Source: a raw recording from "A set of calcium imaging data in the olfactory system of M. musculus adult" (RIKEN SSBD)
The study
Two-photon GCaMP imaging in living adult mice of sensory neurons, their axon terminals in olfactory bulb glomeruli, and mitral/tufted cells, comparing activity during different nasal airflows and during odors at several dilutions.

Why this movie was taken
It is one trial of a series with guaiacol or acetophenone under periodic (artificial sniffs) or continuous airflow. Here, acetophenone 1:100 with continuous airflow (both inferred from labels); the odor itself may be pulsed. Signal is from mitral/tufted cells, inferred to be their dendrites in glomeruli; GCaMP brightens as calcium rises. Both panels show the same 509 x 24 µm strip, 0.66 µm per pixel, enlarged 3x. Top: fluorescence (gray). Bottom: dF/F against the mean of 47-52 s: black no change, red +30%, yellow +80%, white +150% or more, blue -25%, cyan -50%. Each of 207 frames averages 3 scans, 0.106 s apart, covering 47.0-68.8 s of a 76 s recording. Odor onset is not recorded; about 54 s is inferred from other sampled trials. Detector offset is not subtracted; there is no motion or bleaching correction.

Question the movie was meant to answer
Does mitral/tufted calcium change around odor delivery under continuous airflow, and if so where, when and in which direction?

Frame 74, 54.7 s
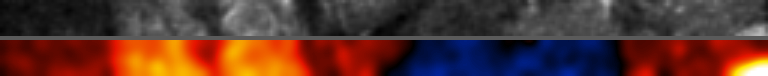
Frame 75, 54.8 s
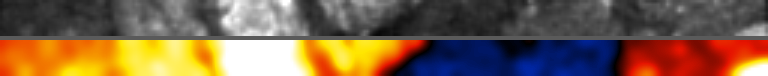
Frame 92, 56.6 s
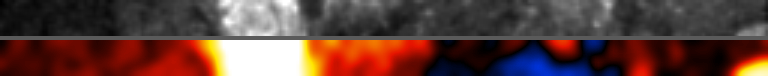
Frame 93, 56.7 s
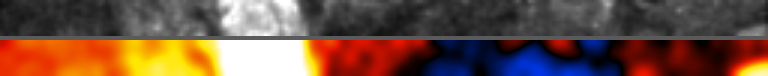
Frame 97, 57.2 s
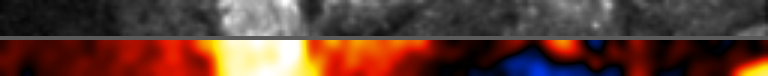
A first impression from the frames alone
The inward tuft joins the first pulse almost at once but runs nearly half a cycle late afterwards. Seen: at onset this tuft rises within about one frame of the strongest pair (under 20% at 54.7 s, about 70% at 54.8 s, still high at 55.0 s), close to the partner's first peak at 54.9 s. In later cycles it peaks 0.2-0.3 s after the partner, while the strongest tuft dips. Inference: a fixed odor-transport or receptor delay should also delay the first pulse. A lag that appears only after the first cycle suggests circuit shaping, such as GABA inhibition recruited by the first burst followed by release, or adaptation that removes the early part of each response. The notes treat the order as fixed and do not separate first pulse from later pulses.

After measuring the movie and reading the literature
One glomerulus's early odor response vanishes after first pulse
In 4 of 4 acetophenone trials of one imaged strip of mouse olfactory bulb, one patch of output-cell dendrites answers the first odor pulse together with its neighbors and again about a quarter of a second later, and from the second pulse on only the late answer remains; the cause is untested.

Untested first: no sensory axon recording, no drug and no odor waveform were available, so the cause is open. The likely source paper could not be opened.

Olfactory bulb glomeruli are read out by dendritic tufts of mitral and tufted cells. Ten odor pulses, 0.6 s apart, drive several tufts in this strip. The reader proposed that the tuft inward of the strongest joins the first pulse on time and runs late afterwards. That holds in 4 of 4 acetophenone trials: first half-rise within 0.01 s of the outer partner (nominal, sampled every 0.106 s), and in all nine later pulses 0.17-0.23 s late in two continuous-airflow trials and 0.27-0.39 s late in two periodic ones.

Measurement changes the finding. The first response has two maxima in 4 of 4 trials and 33 of 36 sub-regions. The second sits on the tuft's later 0.6 s grid within about 0.07 s; the first is 0.23-0.30 s off and does not return. So the tuft loses an early response rather than shifting as a whole.

Against a simple story: the partner's first half-rise is also 0.15-0.17 s early on its own grid in continuous trials, so part of the change is general; the strongest tuft hardly shifts. The neighboring inward region shares the late rhythm, and subtracting it leaves 57-60% of the late modulation in continuous trials but only 31% in periodic ones. The late signal may therefore be partly diffuse. Another region also has an off-grid first pulse. Guaiacol (0 of 1) does not show the effect: the tuft is 0.22 s late at once, then nearly silent.

Could processing have made it? The three-scan mean and display smoothing limit timing to about 0.03-0.05 s, but act equally on all tufts and pulses and cannot remove one early response. The strip is one optical section, so out-of-focus light can add the shared late signal. Bleed from the bright neighbor supplies at most about a quarter of the early rise; motion is at most a third of a native pixel.

Cause: the inward region darkens at onset, and early glomeruli can inhibit later ones on this time scale (PMC12236928). Equally, receptor adaptation or a stronger first pulse could remove the early part: output after one sniff already resembles 3-10 times weaker odor (PMC4672005), though with far smaller delays. The interpretation is partly supported.

First-sample effects and interglomerular inhibition are known. Left as new, for one tuft in one strip of presumably one mouse, is the loss of the early of two responses, leaving near-antiphase.

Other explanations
1. Receptor or terminal adaptation, or a stronger or longer first odor pulse (about 35%). For: P's first response is largest and also rises early on its own grid in continuous trials; MT output after one sniff resembles 3-10x weaker odor (PMC4672005); MT diversity largely mirrors glutamate input (PMC8059884). Against: reported delays are about 4-24 ms (median), not 200-300 ms; S's timing hardly changes. Adaptation deleting one of two inputs is not excluded.
2. The late part is wholly or partly diffuse or out-of-focus signal shared with R1, and the tuft itself responds mainly to pulse 1 (about 30%, overlaps others; stronger for periodic trials). For: R1 subtraction leaves 31% of modulation in periodic trials. Against: 57-60% remains in continuous trials, two maxima persist after subtraction in 4 of 4. The loss of the early part stands either way.
3. Two cell groups in one tuft, the early one adapting (about 20%, overlaps). Early and late maps correlate across repeats 0.65-0.76 versus 0.79-0.82 like with like; small difference, and 33 of 36 sub-ROIs show both.
4. Bleed from S: about 3%. 5. Motion or focus: under 2%. 6. Temporal averaging or display: under 3%; see full report.
7. Fixed delay alone: rejected, equal half-rise 4 of 4. 8. Anticipation of the next pulse: rejected, I has a late peak (60.63 s) after P's last (60.43 s), a check.

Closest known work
Nearest: PMC4672005 (Sirotin 2015; passages opened): MT responses change abruptly after the first sniff, like 3-10x lower concentration, with lower amplitude and longer latency. Same: change after first sampling. Differs: units in awake mice, delays about 4-24 ms, no loss of one of two components. Left as new: in one tuft, the early of two responses is lost by pulse 2, leaving near-antiphase with the strongest tuft.
PMC12236928 (preprint, opened): early glomeruli suppress MT cells of later ones, about 30 to more than 180 ms. Differs: within one sniff, optogenetic probes.
PMC8059884 (opened): glutamate on MT tufts has glomerulus-specific latency and adapting, suppressive or facilitating change over inhalations, matched by MT calcium. I found no near-antiphase switch in the passages read.
PMC8578712 (opened): GABA-B block raises glutamate gain without altering inhalation-linked dynamics; does not test GABA-A.
PMC6597857 (opened): single-inhalation timing. PMC9145232 (opened): odor-pulse coupling with GABA-A clamp. PMC6397952: responses to concentration change. PMC3610170: MT glomerular imaging with sniff-number dependence. PMC8127944: plume tracking with variable lags. All opened in passages only.

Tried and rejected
Phase correlation for motion gave impossible 35-42 px jumps in three trials as tufts lit up; replaced by bounded template search. S bleed rejected as main cause. Fixed delay alone rejected. 'No lag in pulse 1' rejected in strict form: the late part is there. My earlier view that P keeps its timing is withdrawn: its first half-rise is early in continuous trials. R1 subtraction weakens the late part. Gua-Acp_5 is not in the list; no sensory-terminal movie was offered.

